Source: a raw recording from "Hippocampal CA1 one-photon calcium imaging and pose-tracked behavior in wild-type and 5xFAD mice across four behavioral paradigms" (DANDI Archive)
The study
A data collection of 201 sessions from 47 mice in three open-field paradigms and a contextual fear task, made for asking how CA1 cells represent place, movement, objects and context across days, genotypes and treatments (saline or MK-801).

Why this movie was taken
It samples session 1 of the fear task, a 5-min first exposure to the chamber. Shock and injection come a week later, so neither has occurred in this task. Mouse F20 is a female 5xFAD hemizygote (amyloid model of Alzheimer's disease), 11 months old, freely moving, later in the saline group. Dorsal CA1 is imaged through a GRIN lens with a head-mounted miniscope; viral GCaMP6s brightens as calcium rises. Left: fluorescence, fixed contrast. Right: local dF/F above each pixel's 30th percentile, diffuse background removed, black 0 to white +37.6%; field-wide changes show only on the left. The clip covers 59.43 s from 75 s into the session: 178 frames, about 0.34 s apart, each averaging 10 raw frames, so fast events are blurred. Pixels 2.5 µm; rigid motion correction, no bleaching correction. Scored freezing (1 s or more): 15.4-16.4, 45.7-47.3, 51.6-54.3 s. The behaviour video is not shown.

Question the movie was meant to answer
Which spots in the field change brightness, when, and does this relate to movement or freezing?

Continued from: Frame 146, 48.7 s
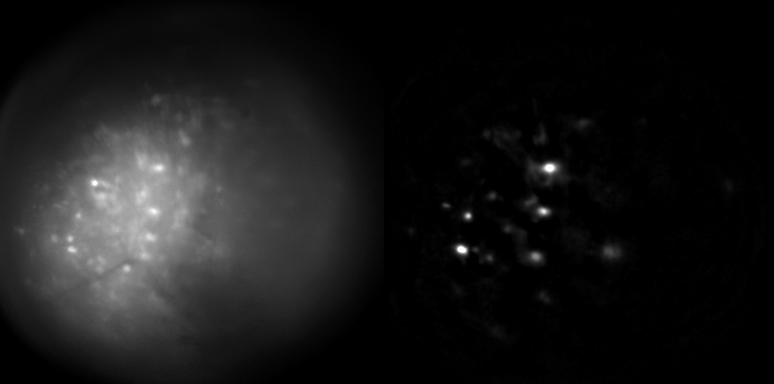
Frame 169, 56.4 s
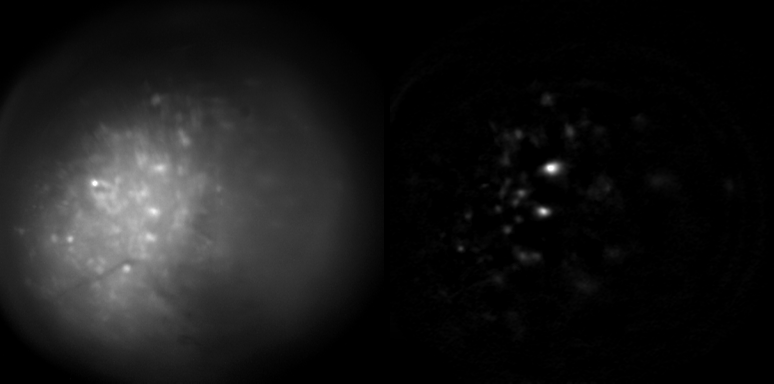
CA1 neurons keep being recruited through the longest scored freezing bout (51.6-54.3 s), so stillness here does not silence the field. The upper burst cell brightens again between 50.7 and 51.0 s, before the bout begins, and is still saturated at 52.4 s with a hazy surround. Its signal remains strong at 56.4 s, so repeated firing is likelier than slow clearance of one burst.

The outer vessel cells fade steadily from before freezing onward, and a small cell that flares around 50 s is nearly gone by 52.4 s. Within the bout, broad patches glow below the vessel from 52.0 s and beside it from 53.1 s, probably out-of-focus cells. Then, with the mouse still scored as freezing, the central soma begins to rise at 53.7 s and saturates by 54.1 s, and a neighbour joins the lower burst cell.

Two small cells beside the central soma brighten at about 54.4 s, as freezing ends, and fade by 56.4 s. Resumed movement, which a higher motion index confirms after 54 s, could have recruited them, but not the central neuron, whose rise came first. This single sequence shows no link.

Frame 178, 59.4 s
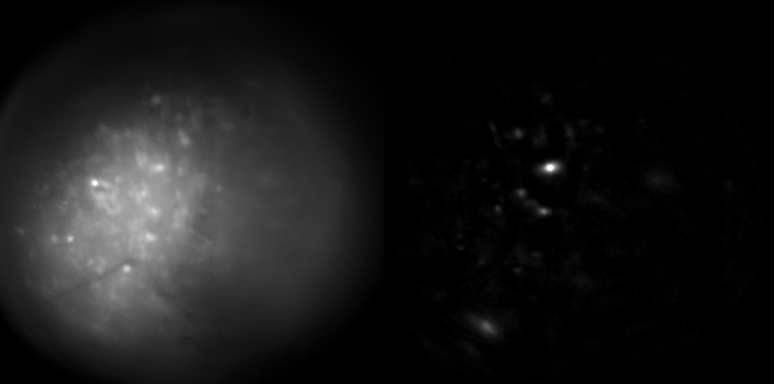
A neuron near the lens edge, beyond the vessel, probably fires an intense burst. Its blurred, elongated soma is absent at 57.1 s and bright by 57.4 s, together with long branches, one forked, that converge on it. They light with the soma, strengthen by 57.8 s and are gone by 59.1 s while the soma only dims, again fitting faster dendritic clearance. It coincides with a spot that was active at 0.0 s, so it has probably fired before; the edge neuron of 41 s lies about 120 µm away and is a different cell. So long a one-sided arbor could belong to a pyramidal cell or an interneuron; edge blur may hide the other side.

The upper burst cell dims until about 57.4-57.8 s, then saturates again by 58.4 s, directly supporting repeated firing over slow clearance. The central soma instead fades, despite a neighbour brightening beside it at 57.1 s.

No freezing is scored. Across the clip, CA1 activity turns over among small groups whether or not the mouse freezes: events begin at about 1.5 per second both in and out of the three bouts, and they do not clearly follow her motion index, so no link is established.

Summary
CA1 neurons encode experience through sparse, shifting activity. Input drives a few cells to burst, inhibition probably restrains the rest, and GCaMP6s reports the calcium, which fades over seconds. Most lit cells are presumably pyramidal, but the ubiquitous CAG promoter does not prove it. Here small groups took turns throughout.

Early strong events came singly or in pairs: intense bursts at 4.4, 5.4 and 13.8 s, with broader recruitment around 13 and 25 s. One neuron fired twice, at 25.9 and 28.9 s, the second time among a cluster of active cells. The central neuron had the most extensive cell-wide event at 32.2-32.9 s, a sudden jump from a moderate plateau. Strong bursts then grouped near 36, 41-42 and 45 s, and activity lulled around 46-48 s. The upper burst cell of 41 s, already active at 7.4 and 11 s, was re-engaged at 48.7, 51.0 and 58.4 s, and a lens-edge neuron burst at 57.4 s. That neuron matches a spot active at 0.0 s, not the edge neuron of 41 s. The poorly labelled side showed only blurred glows, so it was largely unsampled.

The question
The movie answers this partly. It clearly shows which spots change and when: scattered cell bodies at 0.0 s, a central cluster at 13.4 s, the compact outer cell at 31.9 s, several separate bursts at 41.0-42.0 s, and the upper and lens-edge cells at the end. The high-baseline cell, bright in raw fluorescence throughout, mostly reflects resting signal.

A link to freezing is not shown. Events began at about 1.5 per second both in and out of scored freezing. One cell fired strongly inside the first bout (16.1 s), a lull overlapped the second but outlasted it, and the central neuron rose again before the third ended (53.7-54.1 s). Nor did event counts clearly follow the body-motion index in 2-s bins (rank correlation 0.19). The same count in another 5xFAD mouse with fifteen bouts fell from about 2.6 to 1.1 per second in freezing, so a link can be detected; six seconds of freezing here is too little to exclude one. Position is unknown, and slow decay obscures when firing stopped.

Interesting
1. Fine branches repeatedly dimmed before their somata. Where they could be measured apart and scaled to their own peaks, branches usually fell to half in about 1.0-1.3 s and somata in 1.7-3 s or more, though one cell (16.1 s) showed no difference. GCaMP6s transients also decay more slowly in somata than in dendrites of cortical layer 5 neurons [PMC6974354]. Faster dendritic clearance is likely, but continued somatic firing could contribute. I am confident of the order, less of the cause. Two-photon imaging of soma and dendrites with somatic recording would test it.

2. The central and upper burst neurons were re-engaged repeatedly. This could reflect place fields, raised excitability or amyloid-related hyperactivity, which in APP/PS1 mice appears during exploration but not at rest [PMC9723144]. I am fairly sure of the re-engagement, unsure of its cause. Test it by aligning each cell's trace to position and speed, and comparing wild-type littermates and later sessions.

3. Strong bursts in separated cells fell within 1-2 s near 28.5, 36, 41-42 and 45 s. Shared excitation or briefly weaker inhibition could align them, but these groupings do not exceed what randomly time-shifted cells produce once adjoining spots are merged, so chance is enough for now. Repeat the test on the full-rate, full-length recording, then record field potentials or interneurons simultaneously.

